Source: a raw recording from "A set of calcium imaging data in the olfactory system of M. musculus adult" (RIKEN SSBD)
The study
In vivo two-photon GCaMP imaging of the adult mouse olfactory system, from sensory neurons to mitral/tufted cells, comparing activity during nasal airflow (natural breathing, artificial sniffing or continuous flow) and during odors at several dilutions.

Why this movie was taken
It is one of many trials, not chosen for what it shows. It films mitral/tufted cells in the olfactory bulb (glomerular dendrites, inferred; GCaMP variant not recorded). From the file labels, the odor is 'Hex' (hexanoic acid or hexanal) at 1:100, with periodic airflow, one artificial sniff per 0.6 s; sister trials use continuous airflow. Both panels show the same 509 x 24 µm strip, 0.66 µm per pixel. Top: fluorescence in gray, lightly smoothed. Bottom: dF/F against the mean of 47-52 s, blurred 4 µm: black no change, red +30%, yellow +80%, white +150% or more, blue -25%, cyan -50%. 207 frames, 0.106 s apart, each the mean of 3 scans, cover 47.0-68.8 s of a 76 s recording. Stimulus and sniff times are not recorded; odor onset near 54 s is inferred from other sampled trials and may not hold here. Motion and bleaching are uncorrected; detector offset is not subtracted.

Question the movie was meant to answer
Does fluorescence in this strip change over time under periodic airflow and odor, and if so when, where and in which direction?

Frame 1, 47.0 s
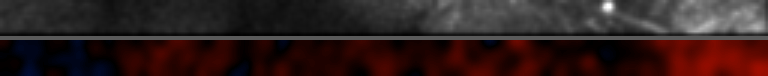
Mitral and tufted cells, the output neurons of the olfactory bulb, send apical dendrites into glomeruli, where each tuft collects glutamatergic input from sensory neurons expressing one odorant receptor. Periglomerular and short-axon cells shape that input by inhibition, so an odor can raise or lower a tuft's activity. GCaMP reports the calcium that enters with spikes and synaptic drive. In other work, airflow alone can also drive the bulb, because many olfactory sensory neurons respond to mechanical pressure as well as to odorants (PMC3027679). This trial asks how an artificial sniff every 0.6 s and a hexanoic acid or hexanal stimulus shape that output.

The strip probably crosses several glomerular territories: neuropil is dim along one half and brighter in the other, where a compact bright body, perhaps a small soma or a dendrite in cross-section, lies near a thin process. The tissue is not uniformly at rest. The brightest neuropil, at the end beyond that process, sits about 15% above its own 47-52 s mean, while the rest is patchy and within about 6% of baseline. That probably reflects ongoing or sniff-driven activity before the odor, but one frame cannot separate it from tissue motion or slow drift.

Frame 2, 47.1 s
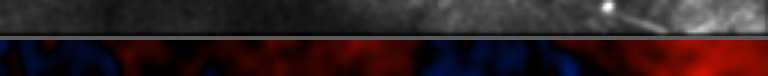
The tufts in the brightest neuropil, beyond the thin process, keep their raised calcium: their signal is now about 18% above the 47-52 s mean, and the rise reaches back along the process. The process gains signal together with the far tufts, so it is probably one of their dendrites. Staying up across two frames makes single-frame noise a poor explanation there, and a sniff-driven or spontaneous calcium rise remains plausible.

The neighbouring neuropil, on the other side of the bright body, goes from about 6% above its mean to about 3% below it within 0.1 s. So small a loss could be calcium clearing after an earlier volley, since GCaMP dims over a few tenths of a second, and inhibition from periglomerular or short-axon cells could hasten it. The bright body shifts by far less than a micrometre, which gives no sign of sideways tissue movement, though a small change of focus is harder to rule out. The dim half only flickers weakly around baseline, showing no clear response.

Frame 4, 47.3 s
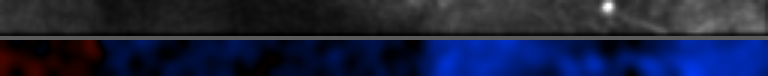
The tufts in the brightest neuropil lose their raised calcium signal, falling over about 0.2 s from roughly 18% above the 47-52 s mean, through that mean, to about 18% below it. The neighbouring neuropil, already slightly low, falls first and reaches about 15% below, so the two territories decline in sequence. This would fit the falling phase of a sniff-locked cycle with different timing in each glomerulus, as airflow drive wanes and calcium is cleared. Because the reference averages over several 0.6 s cycles, a trough below it does not require inhibition, though periglomerular cells could sharpen the fall.

The bright body holds its place and dims by only about 6%, so a lateral shift does not explain the loss. The thin process fades too, by about the same step as the far tufts' first decline, as a dendrite sharing their activity would. A small focal shift remains possible. The dim half changes little. A repeat about 0.6 s later would support sniff coupling.

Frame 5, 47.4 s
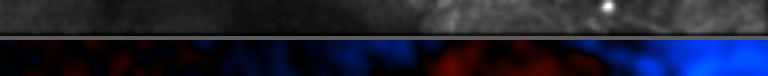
The tufts in the neuropil before the bright body regain calcium signal while those at the far end keep losing it, so the two territories, probably different glomeruli, are now out of step. The first rises within 0.1 s from about 15% below its 47-52 s mean to slightly above it. The far end deepens to roughly 27% below. The territory that fell first also recovers first, which would fit a renewed sniff-driven volley of sensory input reaching glomeruli with different latencies. GCaMP can rise this fast when spikes and synaptic drive admit calcium, while the far end's slower descent suits calcium clearance.

Opposite changes argue against a uniform focal shift, but uneven tissue motion remains possible, because fine processes in the recovering neuropil also look crisper. The recovery stops sharply at the border with the dim half, where signal stays slightly low. A full 0.6 s cycle has not yet passed, so sniff locking is untested.

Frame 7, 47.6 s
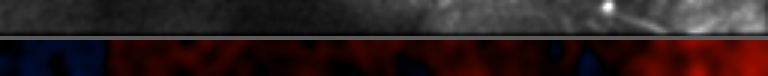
The tufts at the far end regain calcium signal about 0.1 s after those before the bright body, so the far territory again follows its neighbour. Its signal climbs from roughly 27% below the 47-52 s mean to about 13% above within 0.2 s, while the neighbour peaks midway, near 10% above, and is already slipping back toward its mean.

The far end has now gone from high to low and back to high in about 0.6 s, the artificial sniff period. This is the first support for sniff locking, with sensory input probably driving each glomerulus at its own latency, but one cycle cannot establish it. Rhythmic tissue motion could produce the same timing. However, sister trials of the same strip under continuous airflow lack this 0.6 s rhythm, so the animal's own breathing or pulse is a poor explanation, although sniff-pulse motion stays possible. A gain of about half in 0.2 s is within reach of GCaMP. The dim half moves only slightly above its mean at its near end.

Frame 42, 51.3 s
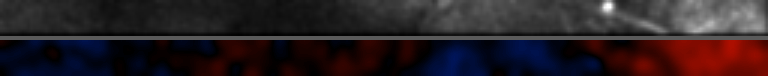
The tufts of both bright territories are still cycling in unchanged order nearly four seconds later, so this is a sustained rhythm; individual peaks vary in height, but they neither grow nor fade. The tufts before the bright body dip and recover first, and those at the far end follow about 0.13 s behind, less than a quarter of a cycle, swinging in this cycle from about 26% below their 47-52 s mean to 25% above it. They are still raised while their neighbours have slipped below their mean.

The repeat, with a period of 0.60 s, strengthens sniff locking, with airflow probably driving sensory neurons, perhaps mechanically, and each glomerulus receiving its volley at its own latency. In rats too, pulsed but not continuous nasal airflow paces the bulb's slow rhythm (PMC3027679), and continuous-airflow sister trials of this strip lack the beat. If the odor starts near 54 s, no odorant is needed for this. The thin process pulses in step with the far tufts, as one of their dendrites would, and the bright body stays in place, so motion is a weak alternative. The dim half is not silent: most of it ripples at the same period by only 3-5%.

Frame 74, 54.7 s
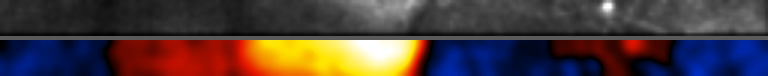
The tufts in the formerly dim half now respond strongly, probably to the odor, since this begins close to the inferred onset near 54 s and at the same moment in three sister trials, with pulsed or continuous airflow. Next to the bright neuropil their signal goes from baseline to about 70-150% above its 47-52 s mean within about 0.2 s, and it has barely declined 0.1 s later. A neighbouring territory rises about 35%, then loses nearly half of that in the next 0.1 s, while the far end of that half slips about 8% below its mean. Such sharp steps suggest separate glomeruli whose receptors differ in affinity for the odorant. Dim at rest therefore meant weakly driven by airflow, not unresponsive.

The tufts before the bright body rose as usual at 54.1 s, but a full sniff period later they remain about 11-12% below their mean. This missed upswing could reflect lateral inhibition recruited by the active glomeruli, though one cycle cannot exclude a shifted sniff phase. The far territory is still low, as it was one cycle earlier, while neuropil around the bright body and process is raised by about 10%. The bright body stays in place, so motion cannot readily explain the large response.

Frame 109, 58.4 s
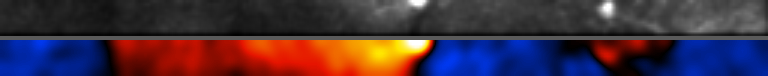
The odor-responsive tufts now fire in volleys: nearly four seconds into the presumed odor, their calcium falls close to its 47-52 s mean, jumps within 0.1-0.2 s to about 50-130% above it, then declines, repeating after about 0.6 s. Sister trials with continuous airflow show the same volleys, so pulsed odor delivery probably sets this beat, with or without the sniff. The more weakly driven territory now peaks near 40-47%, together with its stronger neighbour, but falls sooner and dips below its mean between volleys. Its peaks have grown as the neighbour's shrank, so odor recruitment has evened out somewhat.

At the border with the bright neuropil, a compact body has lit up, probably a juxtaglomerular tufted cell soma; in other work such odor-tuned cells cluster within 20 µm of their glomerulus (PMC3578271). It starts each volley from a higher level than the last few, still about 75-100% raised while the tufts around it empty, which would suit slower calcium clearance from a soma. The older bright body has not moved.

Both bright territories now stay below their mean, and the one before the bright body has lost about two thirds of its ripple, so the missed upswing was not just a shifted phase. The outer end of the formerly dim half has also sunk 10-20%. Lateral inhibition is probable; in other work, stronger glomerular excitation comes with stronger suppression elsewhere (PMC11908152). Drift or bleaching could contribute.

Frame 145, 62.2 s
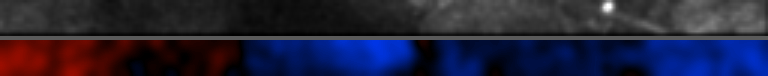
The odor response has ended after a last volley at 60.1 s, and the tufts it drove hardest are now depressed: throughout a full sniff cycle they stay about 8-19% below their 47-52 s mean, with almost no upswing. The stimulus has probably stopped, though adaptation could contribute. The deepest loss lies where the response was strongest, so fatigue of sensory input, afterhyperpolarization or lingering inhibition are all plausible. The less strongly driven neighbour undershoots as deeply, by about 18%, but only until about 61.2 s, and then ripples 3-10% above its mean; two glomeruli sharing one odor thus recover on different clocks. The compact body at the border empties more slowly than the tufts beside it, reaching baseline near 62 s, as a soma might.

The two bright territories have recovered their airflow rhythm in the old order, beginning within 0.3 s of the response's end. Tufts before the bright body rise first, to about 20% above their mean, and the far territory follows from roughly 30% below to about 10% above. This recovery makes drift or bleaching a poor explanation for their earlier suppression and favours reversible inhibition by the odor-driven network. The outer end of the dim half, also low during the odor, is now about 10% raised, perhaps as release from inhibition.

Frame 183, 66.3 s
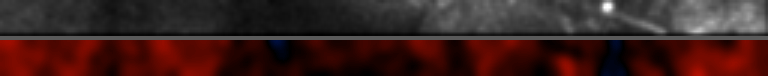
The tufts that responded most strongly to the odor have largely recovered from their depression. Their sniff ripple returned near 64 s, and their calcium now dips only about 5-10% below the 47-52 s mean in each cycle and climbs about 5% above it, instead of staying low throughout. A loss this reversible fits lingering inhibition, afterhyperpolarization or input fatigue wearing off, and makes bleaching or lasting damage unlikely.

The airflow rhythm continues in the bright territories in the old order. Tufts before the bright body swing from about 5% below to 25% above their mean, and the far territory follows 0.1-0.2 s later, from about 30% below to 14% above. The first territory peaked near 28% at 63-64 s, more than before the odor, and its troughs are shallower too, so its whole cycle has shifted upward. That suggests extra drive or release from inhibition rather than a larger volley, though a fine process there also brightens and a small focal change could add to it.

The outer end of the dim half stays about 5-15% raised all cycle, and the weakly odor-driven territory beside it sits about 10% up. That is long for a brief rebound, so slow drift competes with release from inhibition; but the same rise follows the odor in sister trials, including those without sniff pulses, which favours a real after-effect.

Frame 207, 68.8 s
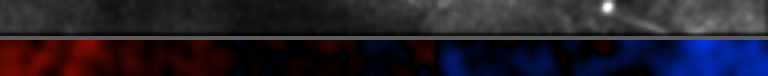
The mitral and tufted cells have settled back near, but not fully to, their pre-odor state, with airflow again the dominant drive. Over the last sniff cycles, the tufts before the bright body climb within about 0.2 s from about 5% below their 47-52 s mean to 22-29% above it, then decline over 0.3 s. The far territory follows 0.1-0.2 s later, from about 33% below to only 6-9% above, and both are falling again at the end. That fast rise and slower decay suits calcium entry and clearance, and the thin process still pulses in step with the far tufts, as a dendrite of theirs would, although focal motion is not excluded.

The tufts that responded most to the odor now dip only about 5%, so their depression has nearly worn off. The outer end of the dim half still averages about 8% above its mean, dipping to about 3-5% while the tufts before the bright body are high and rising again as they fall. Such a small dip in its own sniff phase suggests a fading release from inhibition rather than steady drift alone. The far tufts now peak lower than before the odor, which could be residual inhibition, drift or bleaching.

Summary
Mitral and tufted cell dendrites collect sensory input within glomeruli, and GCaMP reports the resulting calcium. Before odor (47.0-54 s), airflow appeared to pace the two bright territories: their calcium cycled every 0.60 s, the far tufts lagging by about 0.13 s. Most of the neighbouring dim territory rippled by only 3-5%. At about 54.5 s, near the inferred odor onset, that territory surged, its hottest part reaching the top of the scale (+150%). Ten volleys, roughly 0.6 s apart, followed until about 60.5 s. Sister trials with continuous airflow show similar volleys, so pulsed odor delivery probably sets this beat. Meanwhile both bright territories and the outer end of the dim half fell below their 47-52 s mean, and the tufts before the bright body lost most of their airflow ripple, probably through lateral inhibition. After the volleys stopped, the responsive tufts fell about 8-19% below their mean until about 64 s, with little sniff rhythm, then recovered; a weaker-responding neighbour undershot for under a second. By about 61.3 s the bright territories were cycling again in the old order. At 68.8 s the strip was near its pre-odor state, with the tufts before the bright body and the dim half's outer end still about 8-9% high on average and the far tufts' peaks still lower.

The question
Yes, fluorescence changes over time, and the movie shows when, where and in which direction clearly; the causes are only partly answered. Under airflow, the bright tufts rise and fall in sequence, a little under a quarter of a cycle apart (47.0, 47.4 and 51.3 s). The large increase lies in the dim half beside the bright neuropil (about 54.5-60.5 s), with a simultaneous decrease in the bright territories and the strip's outer end, then a local decrease in the responsive tufts (62.2 s) and recovery (66.3 and 68.8 s). Odor and sniff times are unrecorded, so their link to these changes is inferred, but the 0.6 s pre-odor ripple is absent from both continuous-airflow sister trials, whereas the odor-period response recurs in all three sister trials. Sniff-linked focal motion could contribute to the ripple, but the bright body barely moves and the ripple shrinks during odor, so motion is a weak explanation. Unsubtracted detector offset makes amplitudes approximate, so territories cannot be compared strictly.

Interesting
First, the odor-responsive tufts become more phasic: only the first two volleys overlap strongly, later ones are separated by troughs near baseline, and peaks fall by about a quarter. In continuous-airflow trials of the same strip, peaks barely fall and troughs stay higher. Airflow pulses may clear odorant between volleys, or receptor adaptation or growing presynaptic inhibition may act. The pattern is clear, the cause uncertain; image sensory terminals in the same glomeruli while blocking GABA-B receptors, under both airflows.

Second, the same tufts show almost no sniff ripple for nearly four seconds after the response. That is long for GCaMP clearance and suggests reduced input, afterhyperpolarization or lingering inhibition. I am confident of the depression, which recurs in every sister trial, not its source. Vary odor duration and record mitral/tufted cell voltage alongside terminal calcium.

Third, territories differ in airflow phase, and those most airflow-driven were suppressed when their neighbour responded to odor, then the one before the bright body rebounded above its earlier level. Glomeruli may differ in mechanosensitivity and compete through short-axon or periglomerular cells. The phase order is repeatable; the circuit explanation is moderately likely, and suppression recurs without sniff pulses. Vary sniff pressure with clean air, silence those interneurons, and co-image a calcium-insensitive fluorophore to exclude motion.

